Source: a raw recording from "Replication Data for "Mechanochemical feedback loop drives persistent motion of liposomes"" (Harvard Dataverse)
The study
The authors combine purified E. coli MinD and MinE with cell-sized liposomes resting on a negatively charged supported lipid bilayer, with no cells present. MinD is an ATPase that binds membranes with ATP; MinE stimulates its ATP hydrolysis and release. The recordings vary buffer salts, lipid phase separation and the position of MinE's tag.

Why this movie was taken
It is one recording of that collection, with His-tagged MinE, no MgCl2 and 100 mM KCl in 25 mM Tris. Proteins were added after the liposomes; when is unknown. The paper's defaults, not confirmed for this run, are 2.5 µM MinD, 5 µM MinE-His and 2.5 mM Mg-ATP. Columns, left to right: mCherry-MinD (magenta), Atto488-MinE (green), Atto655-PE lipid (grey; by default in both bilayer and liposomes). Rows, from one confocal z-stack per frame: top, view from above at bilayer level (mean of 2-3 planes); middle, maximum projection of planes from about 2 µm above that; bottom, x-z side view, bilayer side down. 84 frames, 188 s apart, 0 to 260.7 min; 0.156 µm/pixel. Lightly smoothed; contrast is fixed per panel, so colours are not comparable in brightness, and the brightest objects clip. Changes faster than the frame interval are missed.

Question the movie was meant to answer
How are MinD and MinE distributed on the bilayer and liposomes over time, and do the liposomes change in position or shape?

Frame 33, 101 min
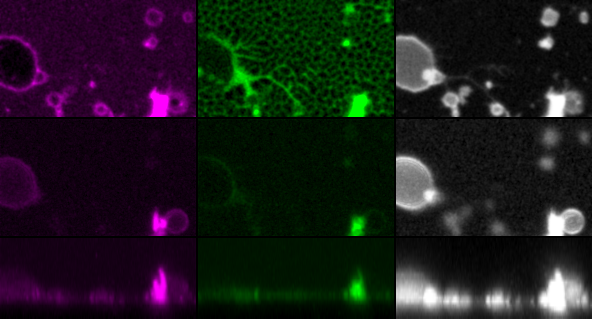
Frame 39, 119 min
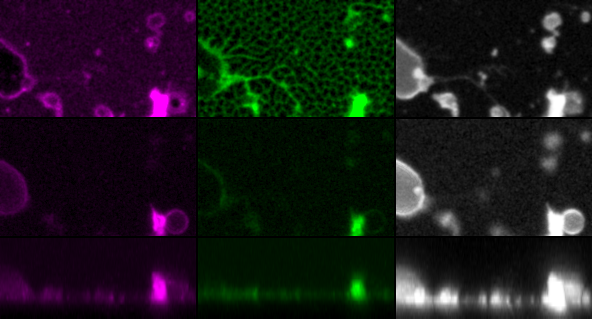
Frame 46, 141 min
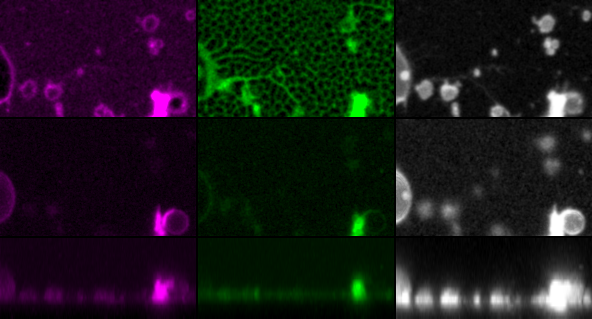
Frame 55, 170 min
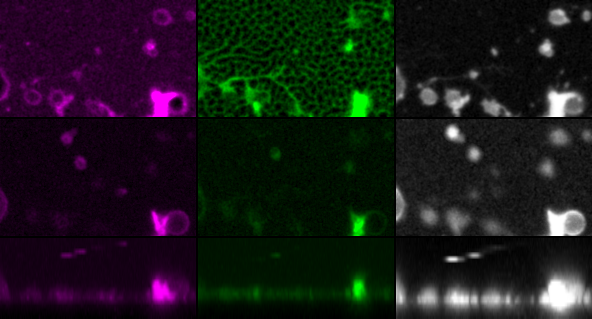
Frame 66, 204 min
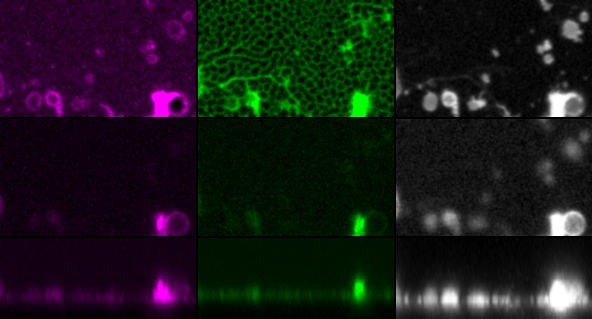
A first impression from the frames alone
Contact followed by reversal: a vesicle meets a neighbour, forms a lipid bridge, then turns and moves away with MinE on the former bridge side. Seen: the vesicle creeps toward its neighbour and a lipid bridge joins them by about 119 min. The bridge is lost by about 141 min. By about 151 min MinE lies on the vesicle's new trailing side, and it moves steadily away for the next hour. Inference: a bridge or neck may collect MinE and so set a new rear, which would look like contact inhibition of locomotion in a protein-lipid system. The large liposome also began by moving away from the side where it was tethered to the clump. Neither the background nor the known Min cycle predicts that contact resets polarity. This is a single event, so coincidence is possible.

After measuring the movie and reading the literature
Vesicle turns after contact; MinE gathers elsewhere
A small vesicle moved by bacterial Min proteins touched a neighbour and later turned back, but in this one event MinE gathered on a different side from the contact, so contact-set polarity is not supported, although some role for contact in the turn cannot be excluded.

What could not be shown comes first. Whether contact makes reversal more likely is unresolved: there are three usable contacts, one reversal and no manipulation. Two tests the contact-polarity claim needs came out against it.

MinD and MinE can make liposomes creep over a supported bilayer. The first reader proposed that touching a neighbour resets a vesicle's polarity by gathering MinE at the bridge.

The encounter is real. In frames 27-38 a small vesicle moved 2.1 µm towards a neighbour with MinE at its rear. Lipid signal bridged them from about 110 to 129 min. The vesicle slowed, slid left while still bridged, then turned to the right, and the gap grew from 3.2 to 5.0 µm. The final turn, 170-178°, is the largest in its track.

The proposed mechanism fails. The bridge lay below, near -75°; the new MinE patch lay left, near 160°, with the bridge side much dimmer. Motion had already swung up and right while MinE was on the right or unpolarised. Overall, MinE position fits the step before better than the step after (0.10, interval 0.04-0.19). Sampling every 188 s and shape change limit this ordering. The vesicle did not flee steadily: the gap stayed near 5 µm from frame 54 to 77 and its downward heading returned. The two other contacts ended in sticking or merging and in passing by.

Some measurements go against a simple 'coincidence' reading. Turns of 90° or more without contact occur only in frames 16-27, when the image edge cuts or nearly touches the vesicle; away from the edge, the only such turns are at this event. So contact may have acted as an obstacle. A tubule grew on the left flank at frames 43-47 and a separate body sat there by frame 48, but of four protrusion episodes not already at the rear only this one became the rear, so the tubule is not established as the cause.

What is solid is narrow: this vesicle moves away from its MinE-rich side in 71 of 76 steps, and so does the Fig-1 liposome (0.97). No comparable encounter was found in five other movies. Plane averaging and smoothing could lengthen an apparent bridge, but would not move MinE to another side.

The nearest paper opened, PMC7986748, describes MinDE-driven tubules and buds, not contact turns. The source paper could not be read; its title states persistent liposome motion. What is left is one unexplained turn after contact, in one vesicle.

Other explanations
1. Bridge or contact collects MinE and sets the rear (first reader). For: slowing to about 20 nm/min while bridged from 55-65; largest turn of the track follows. Against: MinE on another side; heading changed before MinE; two other contacts gave no reversal. About 10%.
2. Mechanical obstruction: the vesicle stalls and slides left along the neighbour, and a later turn follows. For: slowing, sideways motion in frames 39-44, only turns of 90° or more away from the image edge. Against: no force measure; does not explain the later turn right. About 45% as a contributor (not exclusive).
3. The left tubule or its fission re-aims the vesicle. For: side and timing here. Against: tested in a check: protrusion episodes at frames 35, 53 and 65-67, also not at the rear, did not become the rear, so 1 of 4; over 12 protrusion-frames the median angle to MinE four frames later is 58° and to anti-heading 95° (random 90°). About 15%.
4. Artefact of display, averaging or focus. Each top panel averages 2-3 planes, smoothed with fixed gamma, so blur could make or lengthen an apparent bridge and blend bilayer MinE with vesicle MinE; it cannot tell a membrane neck from close membranes. It would not shift MinE by 100-120° or move the vesicle. Under 5% for the motion and MinE side; about 20% that the bridge is not a continuous membrane.

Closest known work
Nearest paper opened: PMC7986748 (passages). Same: MinDE outside vesicles on a supported bilayer, tubules, spreading, and budding without added MgCl2. Differs: no translocating vesicle or vesicle-vesicle contact in the passages read. Left as new: only this single approach-bridge-turn episode, with no established cause.
PMC5161303 (passages): model of contact inhibition in cells; outcomes reversal, sticking, walk-past, chaining; the experiment it cites has 73.3% reversals. Same: outcome categories. Differs: cells with Rac; here 1 of 3 reversed and not with MinE on the contact side.
PMC6823393 (not opened, abstract opening): Min proteins deform liposomes from inside.
PMC6956199 (not opened, abstract): review of self-propelled compartments.
Source paper: not in PMC, not opened.

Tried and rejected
Contact-sided MinE: sector means, rejected. MinE leading the turn: inner rim, whole footprint and outer rim all favour MinE matching preceding motion; a 3-6 px outside ring was inconclusive (-0.00 to 0.10). Tubule side predicts the next rear: my own first idea, not supported beyond this event (1 of 4 episodes). Frequent equal reversals without contact: my own first argument, weakened, because the turns of 90° or more without contact fall in frames 16-27 near the image edge. Rear-MinE measure checked on Fig-1, where it is visible by eye. Lipid dot as drift marker too faint; clump used. Rate of reversal with and without contact: too few contacts.

